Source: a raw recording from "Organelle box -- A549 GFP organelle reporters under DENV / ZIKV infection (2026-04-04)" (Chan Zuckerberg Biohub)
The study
Live A549 human lung adenocarcinoma cells, each well carrying one GFP-tagged organelle marker, were imaged in 3D every 6 h on a spinning-disk confocal, either uninfected or infected with Dengue or Zika virus. The collection records organelles and cell morphology over time under these conditions. The GOLGA2 line has two replicate sets of wells.

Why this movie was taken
It is one uninfected control field, well B4, of 18 control fields with this marker (wells B1 and B4). Left panel: GFP-tagged GOLGA2, marking the Golgi apparatus, as a maximum projection that may not span the full cell depth. Right panel: label-free phase of the same field, one plane. Five frames, at 0, 6, 12, 18 and 24 h after the first; filming began a few hours after virus was added to the infected wells. Scale 0.352 µm per pixel. GFP is shown with gamma 0.7 and fixed contrast, and the brightest parts can saturate. There is no correction for bleaching, drift or focus. Cells can move, divide or detach unseen between frames. The field was not chosen for what it shows and may be uneventful.

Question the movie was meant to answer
In uninfected cells, what do the GOLGA2 signal and the cells' shape, number and arrangement look like over 24 h, and does anything change?

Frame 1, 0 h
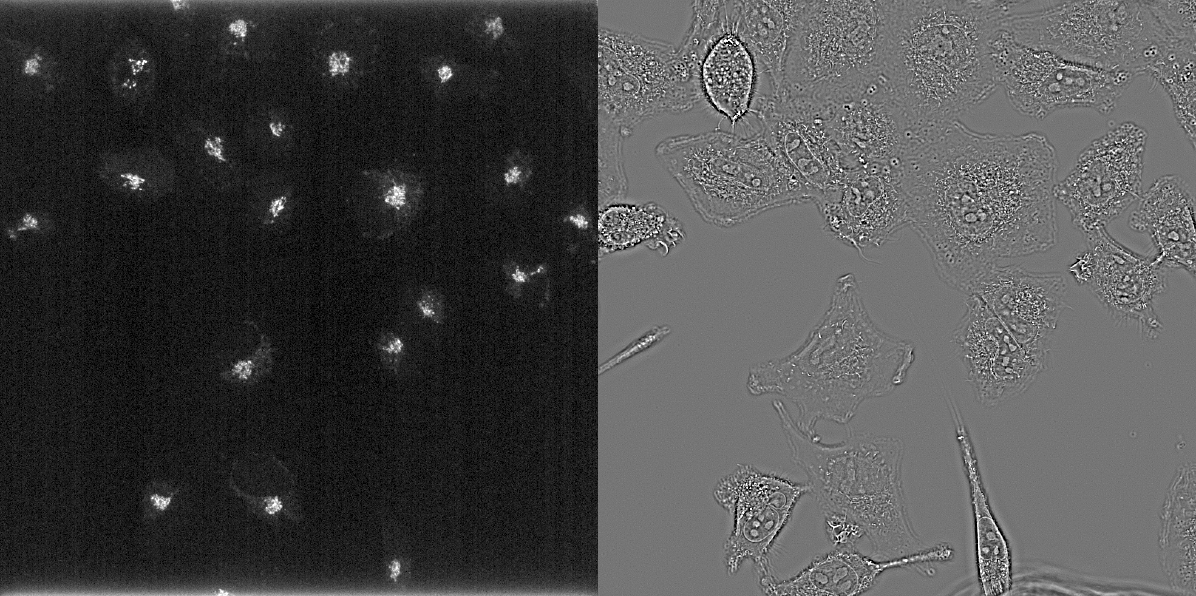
These uninfected A549 lung adenocarcinoma cells are mostly in interphase, each holding its Golgi as one compact body beside or over the nucleus. GOLGA2 (GM130) is a matrix protein on the cis-Golgi face, where it helps tether cargo vesicles arriving from the ER and link stacks into a ribbon. In mammalian cells generally, dynein gathers those stacks along microtubules toward the centrosome, so GOLGA2 position and compactness report on Golgi organisation. Dengue and Zika viruses remodel the ER and mature through the Golgi, so this control shows how much the organelle varies without infection.

The ribbons look intact: about 22 GOLGA2 bodies are in view, each a tight cluster of knotted elements. Two angular cells on the open substrate also carry a thin arc of GOLGA2 along the nuclear edge. In RPE1 cells the Golgi is compact in G1 and extends around the nucleus from S phase into G2 (PMC7290758), so these two may be later in the cycle, which no marker here reports. The large, flat cell keeps a central cluster within a faint halo, and the slender spindle-shaped cell has a single juxtanuclear one. One compact, phase-bright cell near the top differs, its GOLGA2 broken into a clump and separate spots. It may be entering or leaving mitosis, when the Golgi normally fragments, although stress or partial detachment could also explain it.

The culture is subconfluent, with nearly 40% of the field bare, leaving room for spreading, migration and division.

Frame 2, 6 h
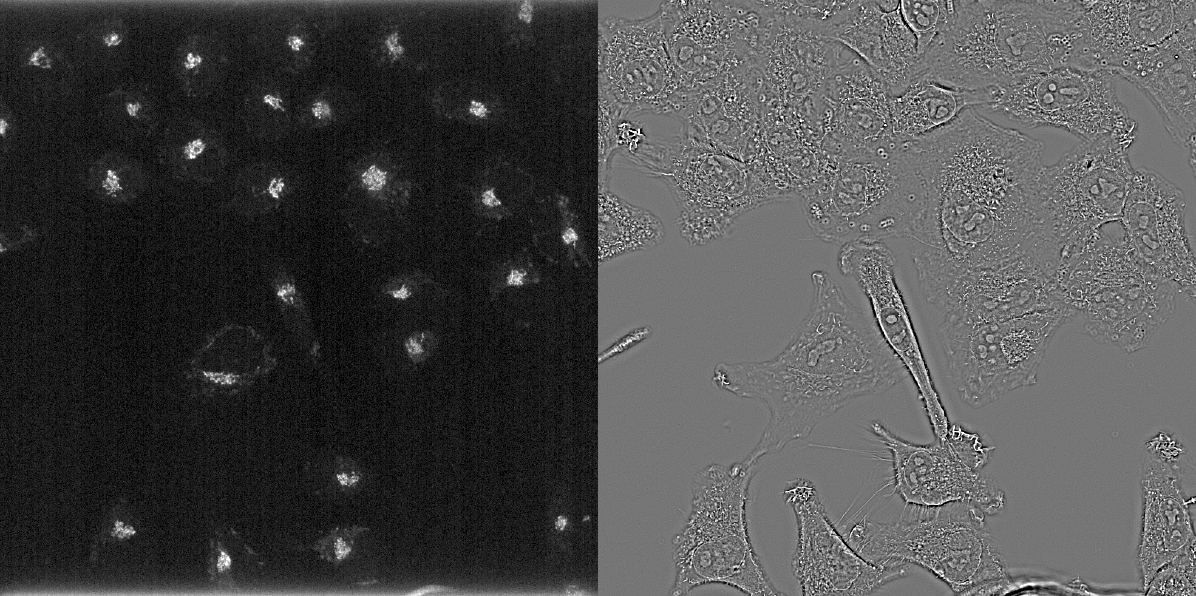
Over these 6 h the uninfected cells migrate and spread while keeping their Golgi compact. At upper right, separate cells now abut the large flat cell, joining a more continuous sheet, and bare substrate falls from nearly 40% to about 30% of the field. The upper cluster is more crowded, and about 27 GOLGA2 bodies are visible instead of 22, but division and movement across the field edge cannot be separated.

The compact cell with scattered GOLGA2 is no longer recognisable, and flat cells with clustered Golgi occupy its neighbourhood. That fits respreading with Golgi reassembly, possibly after mitosis, but its fate was not captured.

The large flat cell's Golgi remains one dense cluster. In the isolated, angular cell below the sheet, the compact cluster has become a band beside the nucleus, and the partial arc of GOLGA2 has lengthened until it nearly encircles the nucleus. This is the extended form described for S-phase and G2 cells (PMC7290758), so the cell may be advancing toward division, although flattening as it spreads could also draw out the ribbon. A spindle-shaped cell now reaches the sheet, its Golgi between the nucleus and the broad end contacting it, suggesting front-rear polarity, though its direction of travel is uncertain.

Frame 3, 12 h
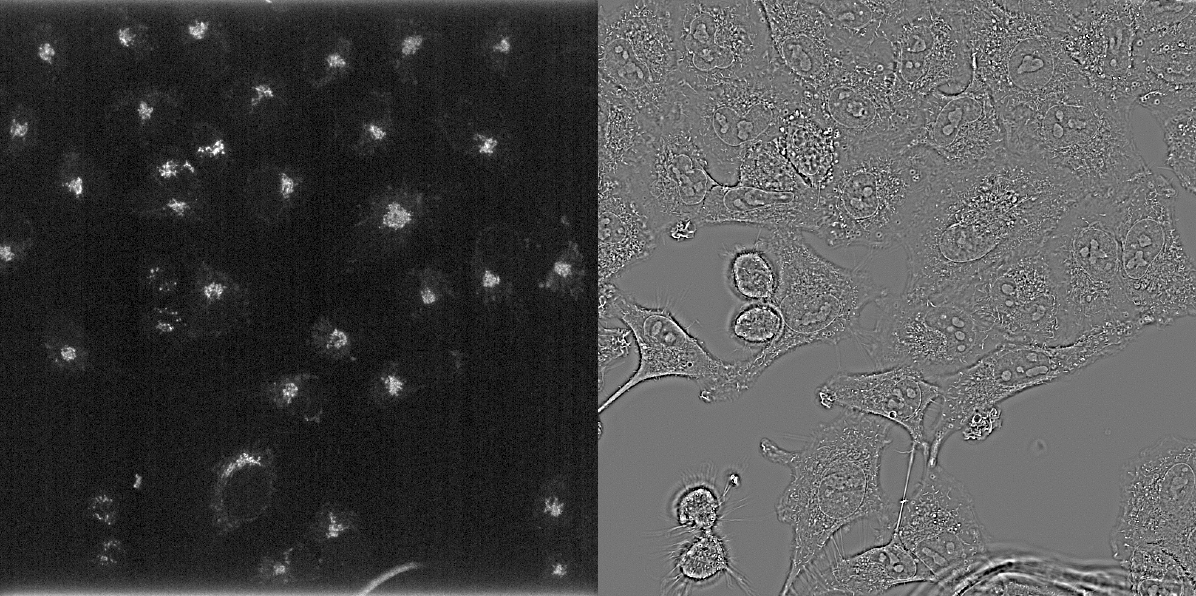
Some of these uninfected cells are now dividing and partitioning their Golgi. Two pairs of rounded, phase-bright cells, one against the sheet's lower-left edge and one on open substrate, look like sisters in late mitosis or cytokinesis. Each partner holds scattered GOLGA2 spots instead of one knot, and retraction fibres anchor the lower pair. The spots are not random: in each sister they form two groups, one at the far pole and one facing the partner, so each daughter inherits Golgi at both ends before joining it into one body. In mammalian mitosis generally, CDK1 phosphorylates GOLGA2 at serine 25; this favours binding of importin-α, which blocks p115 and promotes Golgi disassembly (PMC6754406). Reassembly follows as CDK1 activity falls. The pairs strengthen mitosis as the explanation for the spotted compact cell at 0 h, without proving it.

In the sheet, two adjacent granular cells have bright, broken-up Golgi, possibly new daughters rebuilding ribbons or stressed cells. Most neighbours, including the large flat cell, keep one cluster.

A flat cell below the sheet has its GOLGA2 band and arc curved around the nucleus. It may be the angular cell from 6 h, but it lies some 45 µm from that cell's position, and a flat cell with one compact Golgi, only about 15 µm away, fits as well. A move of the ribbon to the other side of the nucleus is therefore not established.

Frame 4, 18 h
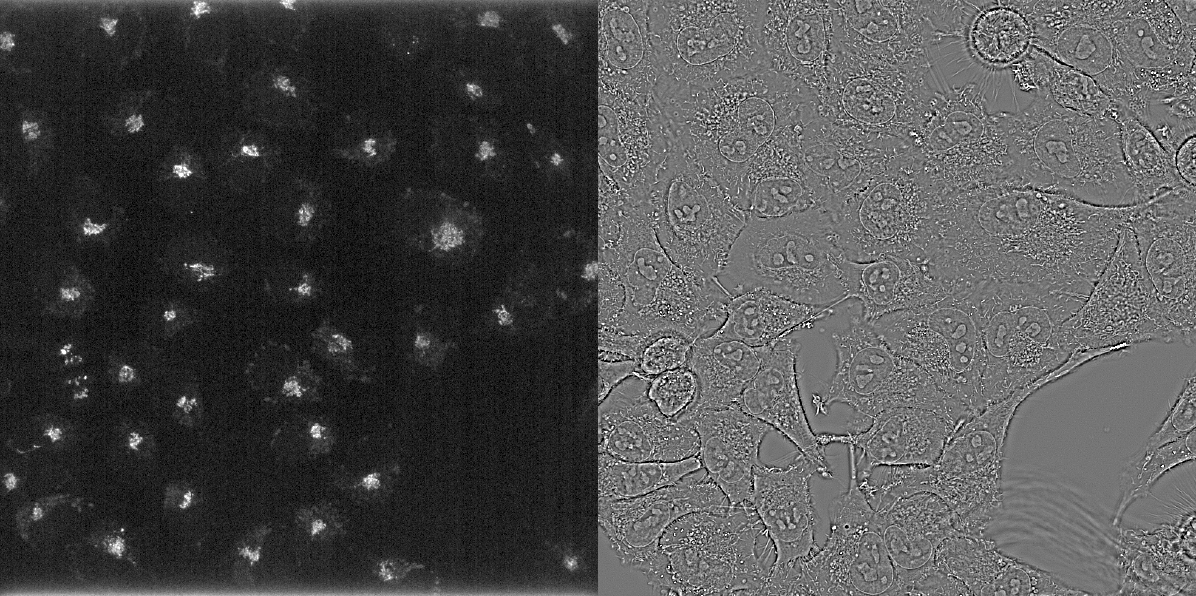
The uninfected sheet is closing over its open substrate while its cells keep dividing. Flat cells now fill most of the lower-left space, leaving small gaps spanned by thin processes; bare substrate has fallen from nearly a fifth to about 5% of the field, and about 44 GOLGA2 bodies are in view instead of 35. Division, spreading and migration from outside the field probably all contribute.

Neither rounded pair from 12 h is recognisable. Flat cells with single compact Golgi occupy both neighbourhoods, consistent with daughters respreading and rebuilding ribbons within 6 h. The two granular cells with broken-up Golgi are also no longer apparent, which favours recovery over lasting damage, though none was followed directly.

A new rounded pair near the left edge again carries two groups of GOLGA2 spots per sister, one at the far pole and one facing the partner; its parent is unknown, though a tapered cell with compact Golgi lay nearby. Near the top, a single rounded cell with retraction fibres has a few small, weak GOLGA2 spots and little else, as expected earlier in mitosis, although part of its Golgi may lie outside the projected depth and its chromosomes cannot be identified with confidence. More rounded cells are cut by the right edge, too incompletely seen to stage.

The large flat cell keeps one central Golgi, now broader and looser, so interphase ribbons vary without infection.

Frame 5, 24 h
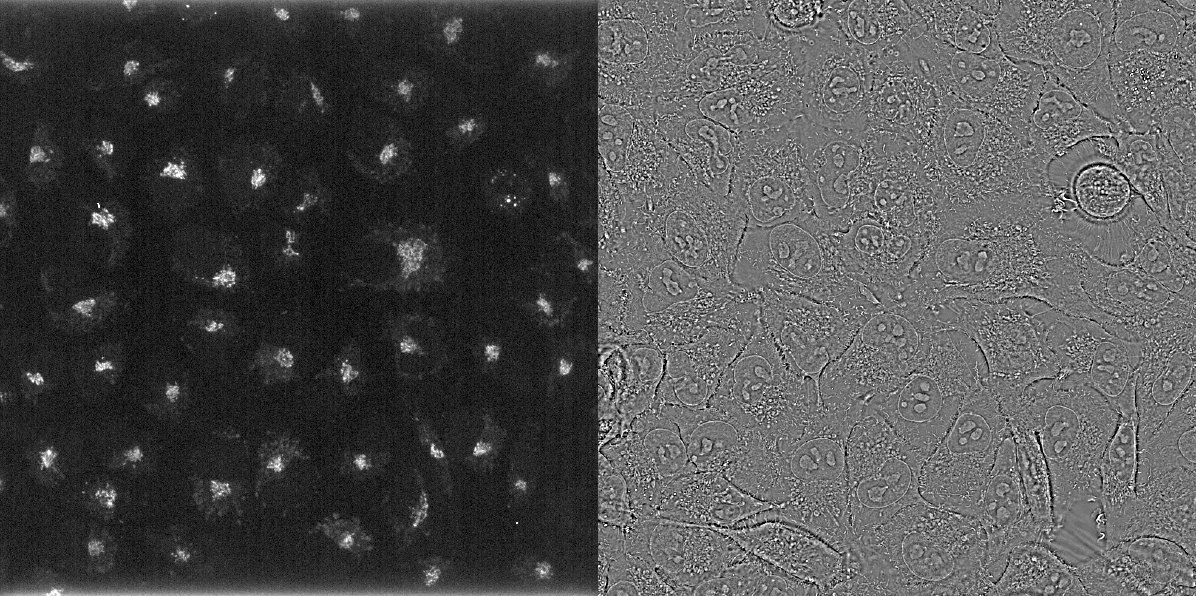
The uninfected cells have nearly completed their monolayer: the large bare area at lower right is now occupied, leaving only a small gap. About 52 GOLGA2 bodies are in view instead of 44, so spreading and migration probably combined with division, although cells may also have entered from outside.

Most cells keep one compact juxtanuclear Golgi as they crowd together. Among the narrow cells near the closing gap, one has its GOLGA2 drawn into a crescent along the cell's long axis, suggesting the ribbon follows cell shape. The large flat cell's Golgi stays an open meshwork beside its nucleus, scarcely wider than at 18 h, so its loosening has lasted without going on to fragmentation.

Division continues at near-confluence. A rounded cell at upper right has a central band resembling a metaphase plate, and its GOLGA2 spots form two groups about 9 µm apart, one on each side of that band, in a diffuse haze. This fits Golgi remnants held near the spindle poles (PMC7290758), a way to give each future daughter a share. A second rounded cell, cut by the top edge, also carries separate GOLGA2 spots. The rounded cell near the top and the pair near the left edge from 18 h are no longer recognisable there; flat cells with clustered Golgi nearby fit mitotic exit and ribbon reassembly, though neither was followed. Golgi scattering at this time therefore appears mainly in rounded, probably mitotic cells.

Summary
These uninfected A549 cells keep the Golgi as one ribbon beside the nucleus while they migrate, spread and divide. GOLGA2 sits on the cis-Golgi, where it helps tether vesicles and link stacks. In mammalian cells generally, dynein draws stacks toward the centrosome, and mitotic kinases break the ribbon up so that both daughters inherit it.

At 0 h the cells form loose clusters with nearly 40% of the field bare, nearly all with one compact Golgi. By 6 h the clusters join into a more continuous sheet. At 12 h two rounded pairs, probably sisters finishing division, each hold scattered GOLGA2 spots, in two groups per sister. By 18 h flat cells with compact Golgi occupy those places, consistent with ribbon reassembly, while another rounded pair and a probably mitotic single cell appear. By 24 h the sheet is almost confluent, and two more rounded cells, one cut by the field edge, have scattered GOLGA2. GOLGA2 bodies rise from about 22 to 27, 35, 44 and 52. Division alone would need a doubling time near 19 h, so some immigration is possible.

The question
The movie answers it clearly for the population and partly for individual cells. The culture goes from subconfluent (0 h) to nearly confluent (24 h), and its cells become flatter neighbours in a sheet. Most interphase cells keep a single juxtanuclear Golgi in all five frames. Scattered GOLGA2 occurs mainly in rounded cells (0, 12, 18 and 24 h), with two granular, unrounded cells at 12 h as exceptions. No lasting, field-wide Golgi breakdown is visible. Signal per Golgi falls by about a third while the field total rises, which could reflect sharing between daughters or bleaching.

Six-hour gaps prevent following most divisions or fates, and projection depth and possible bleaching limit intensity comparisons. One field cannot give the normal range, and infected fields should be compared at matched density and cell-cycle stage.

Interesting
1. Dividing cells sort their GOLGA2 spots. The probable metaphase cell at 24 h has one group on each side of its chromosome band, and all three late-mitotic pairs (12 and 18 h) have two groups per sister, one at the far pole and one facing the partner. Spindle poles probably hold one set, while the inner set may form near the midbody. Confidence is high for the pattern and low for its cause. Imaging chromatin, centrosomes and GOLGA2 every minute through mitosis would show when the inner group forms and how the two merge.

2. The large flat cell remains recognisable and apparently undivided while the population grows around it, and its Golgi loosens into a broad meshwork at 18 and 24 h. Its area at half-maximum brightness doubles over 24 h, from about 34 to 71 µm², while the typical Golgi does not grow. It could be polyploid, senescent or preparing to divide. I am fairly sure of the loosening but not of the cause. DNA content, a cell-cycle reporter and senescence staining would separate these.

3. A few flat, isolated cells (0, 6 and 12 h) carry a band or cluster of GOLGA2 with an arc around the nucleus. In RPE1 cells the Golgi extends around the nucleus from S phase into G2 (PMC7290758), so they may be nearing division; strong flattening is the alternative. Whether the cells at 6 and 12 h are the same is uncertain. Confidence in the cause is low. A cell-cycle reporter and a centrosome label, imaged every few minutes, would test it.

